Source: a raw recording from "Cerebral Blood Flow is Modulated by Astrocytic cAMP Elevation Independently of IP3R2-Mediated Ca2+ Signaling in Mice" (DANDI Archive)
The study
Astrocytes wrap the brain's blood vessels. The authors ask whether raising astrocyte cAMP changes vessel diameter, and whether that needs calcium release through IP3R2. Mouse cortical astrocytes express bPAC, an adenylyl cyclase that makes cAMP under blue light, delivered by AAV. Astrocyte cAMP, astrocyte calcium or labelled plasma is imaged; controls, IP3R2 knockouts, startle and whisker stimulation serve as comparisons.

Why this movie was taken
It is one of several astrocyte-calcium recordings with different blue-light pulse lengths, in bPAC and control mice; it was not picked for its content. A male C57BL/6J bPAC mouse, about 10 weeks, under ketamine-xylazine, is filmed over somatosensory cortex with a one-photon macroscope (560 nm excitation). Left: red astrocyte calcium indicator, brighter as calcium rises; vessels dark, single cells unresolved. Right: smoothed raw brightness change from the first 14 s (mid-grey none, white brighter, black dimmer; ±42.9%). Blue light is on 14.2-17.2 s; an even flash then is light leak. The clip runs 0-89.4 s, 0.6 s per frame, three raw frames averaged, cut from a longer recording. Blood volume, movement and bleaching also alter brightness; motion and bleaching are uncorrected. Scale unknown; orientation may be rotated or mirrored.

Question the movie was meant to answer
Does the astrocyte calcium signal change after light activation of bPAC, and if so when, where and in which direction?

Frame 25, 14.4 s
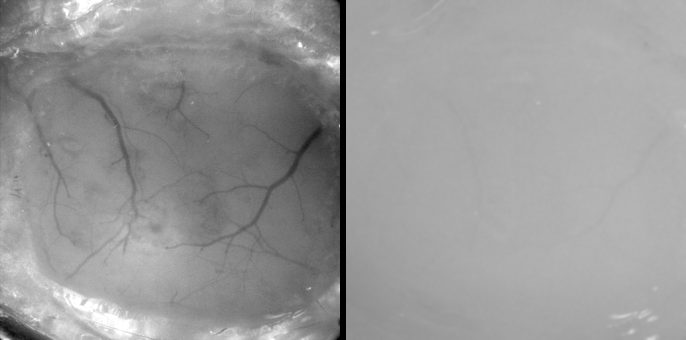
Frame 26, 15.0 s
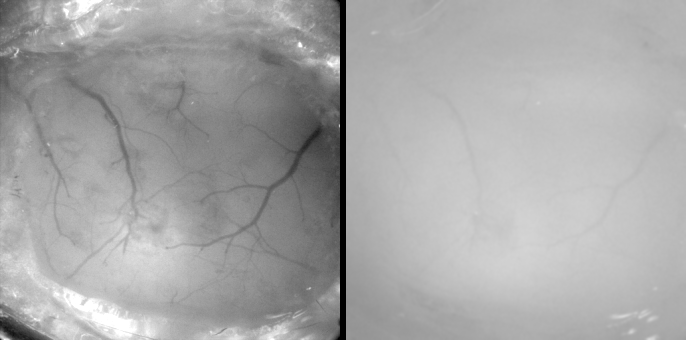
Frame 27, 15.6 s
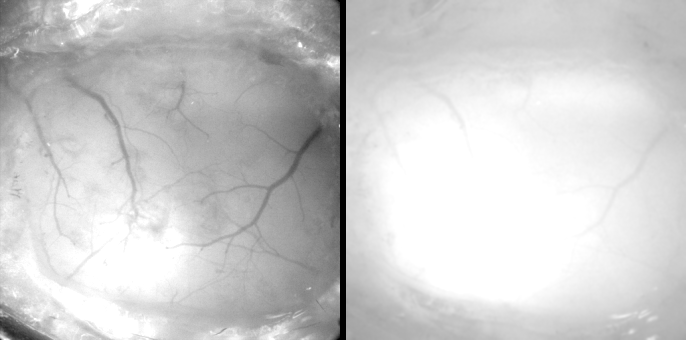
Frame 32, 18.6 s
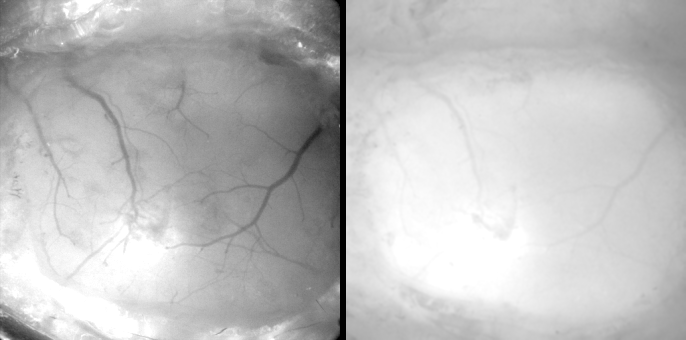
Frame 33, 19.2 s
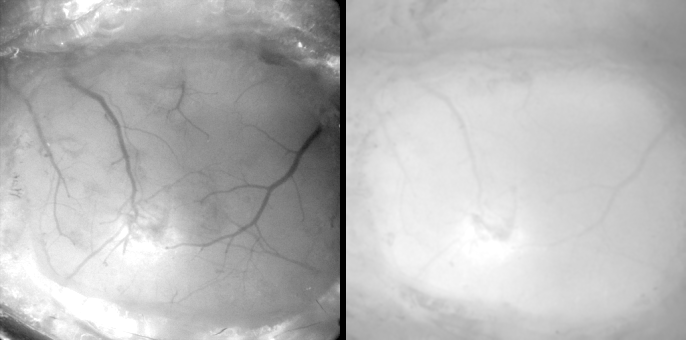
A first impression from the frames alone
The response may peak about 3 s after light onset whatever the pulse length. The frames show the cortex outgrowing the leak flash at 15.0 s, steepening by 15.6 s, levelling around 16.8-17.4 s and falling by 18.6 s. The plateau therefore comes about 2.6-3.2 s after onset. The notes record that a 1 s pulse in the same mouse left the signal climbing for about 2 s after light-off, which also puts its peak near 3 s, and that this peak was larger. bPAC activity outlasts light by seconds in other work, so cAMP is probably still high when calcium turns down. My inference is a self-limiting calcium transient: cAMP triggers it, then store depletion, IP3 receptor inactivation or pump activation sets its timing. Light-off at 17.2 s coincides with the expected peak, so this movie alone cannot separate the two explanations.

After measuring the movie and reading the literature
Astrocyte calcium peak may ignore light pulse length
In one mouse, the calcium signal of brain astrocytes making cAMP under blue light peaked at nearly the same time after a 1 s and a 3 s pulse, and in one of three mice given 3 s it began to fall just before the light went off, which suggests that the cells themselves, not the end of the light, stop the rise.

The decisive tests could not be run: no opened movie has light longer than 3 s, cAMP imaging or an IP3R2 knockout, and only one mouse offers two pulse lengths. The conclusions are limited accordingly.

Blue light makes bPAC produce cAMP in cortical astrocytes, and pooled astrocyte calcium then surges across the exposed cortex. The first reader proposed that it peaks about 3 s after onset whatever the pulse length, because the cells end it themselves.

The observation holds. The change panel clips in up to 94% of pixels, so its plateau is unreliable, but unsaturated, leak-corrected tiles peak at 2.96 s (2.7-3.3 s across leak assumptions). The same mouse given 1 s of light kept rising for about 2 s in the dark and peaked at 3.17 s, with similar half-rise and half-fall. Tripling the pulse neither delayed nor enlarged the peak. The 3 s response was smaller (36 vs 53%), but recording order is unknown and baseline brightness differed.

Evidence against: in this movie (94/94 tiles) and in 044 (143/143) the signal is still rising in the last lit frame, as expected if light-off ended it. Peaks span 2.3-3.4 s in three mice, and stronger local responses peak earlier, so there is no fixed 3 s clock.

One of three 3 s movies separates the explanations. In 052 calcium falls in 93% of 120 tiles while light is on. A leak drop of 8%, from LED droop or a partly dark raw frame averaged into that frame, could fake this. Two leak-only pixel sets give ratios of 0.98 (0.93-1.03) and 1.01 (0.95-1.08); a third, of 37 pixels, is too noisy to decide. The fall is therefore likely real, but rests on one frame in one mouse. Two of two controls show only the flash.

My reading is that light-off does not set the peak (about 75%). Store depletion, receptor inactivation and pumps are untested. One second may already saturate bPAC, whose activity outlasts light (recalled, not confirmed here), making both pulses nearly one stimulus. cAMP itself may also fall early.

The source paper was not found in the open literature; its pulse-length recordings suggest that it plots such traces, which I could not check. The nearest opened paper is PMC8019746: with a light-driven Gq receptor in cortical astrocytes, 1 s of light saturates calcium, 3 s gives similar peaks and 3 min a single smaller transient. What is left as new is similar behaviour after direct cAMP production, in a very small sample: a new case of a known kind. Pulses of 6-10 s in several mice, with matched cAMP imaging, would decide.

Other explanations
1. Light-off ends the response: contradicted by the 1 s movie and by 052, but fits main and 044 taken alone; 0.15-0.2. 2. One second already saturates bPAC and the enzyme stays active for seconds (lifetime recalled, not confirmed in opened papers), so both pulses are nearly one stimulus: 0.6; compatible with self-termination and makes pulse-length invariance unsurprising. 3. cAMP itself peaks and falls near 3 s: not excluded without cAMP imaging; 0.15. In HeLa, bPAC cAMP amplitude and duration follow light duration. 4. Leak or clipping makes the plateau: clipping affects the displays, but unsaturated corrected tiles keep the peak; leak moves it by +-0.3 s. 5. LED droop, or a partly dark last raw frame (17.2 s) averaged into frame 29, fakes the 052 fall: needs 8% less leak; two of three leak-pixel sets argue against it; 0.1. 6. Blood volume shapes the fall: tens of percent within seconds is too large (inference); may affect the tail. 7. Photoactivation of the red indicator: controls with 1 and 0.2 s show none, but no 3 s control was available and indicator identity is not recorded. 8. Order effect or bleaching: session order unknown; may explain the smaller 3 s response and confounds the one pulse pair.

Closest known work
Nearest: PMC8019746 (opened), Iwai et al. 2021: Gq-type Opto-alpha1AR in cortical astrocytes in vivo, RCaMP, LED 1 s, 3 s or 3 min. 1 s sufficient to saturate calcium, 3 s similar peak amplitudes, 3 min a single transient with a smaller peak; repeats at 1 min fell about three-fold. Same: brief blue light, cortical astrocytes in vivo, longer light gives no larger peak, self-terminating. Differs: Gq receptor, not direct cAMP production; cell bodies by two-photon. Left as new: similar timing after 1 and 3 s of direct cAMP production (1 mouse), and a fall during light (1 of 3 movies). PMC6981284 (opened), Oe et al. 2020: noradrenergic axon stimulation; calcium nearly saturates above 3 s and lasts 17 s vs cAMP 38 s. Differs: natural transmitter acting on separate receptors. PMC12440239 (opened): ChR2 in slice astrocytes; high duty cycles reduce repeat responses. PMC5544736 (opened): bPAC cAMP in HeLa follows light duration. PMC10487464 (opened): Opto-alpha1AR and vessels. PMC12554215 (opened): DdPAC in cortical astrocytes; passages read give no calcium time course. PMC4298566 (opened): bPAC in sperm; a section heading states cAMP does not affect calcium.

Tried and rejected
Right panel: rejected, clips at 42.9%. Leak from the first lit frame: includes early calcium, kept only as an upper bound. In 052 non-responding pixels (2 px) and the first reflection set failed as leak monitors; a new selection that ignores frames 26-29 worked. My earlier statement of a 1-2% steady leak in main and 044 was too tight: the sets range from 0.977 to 1.04. Papers searched for bPAC lifetime gave no number in the passages returned. Motion is negligible. A fixed 3 s peak in every mouse is rejected. Could processing make the result? Averaging three raw frames limits timing to 0.6 s bins, and peak times are interpolated; the last lit frame could hold a partly dark raw frame, tested in a check. The 8-bit fixed-contrast display clips bright areas, which were excluded. One-photon projection pools all depths and cells, so a staggered set of cell responses could shape the peak; not testable here. The excerpt starts at raw frame 255 and does not affect the peak.

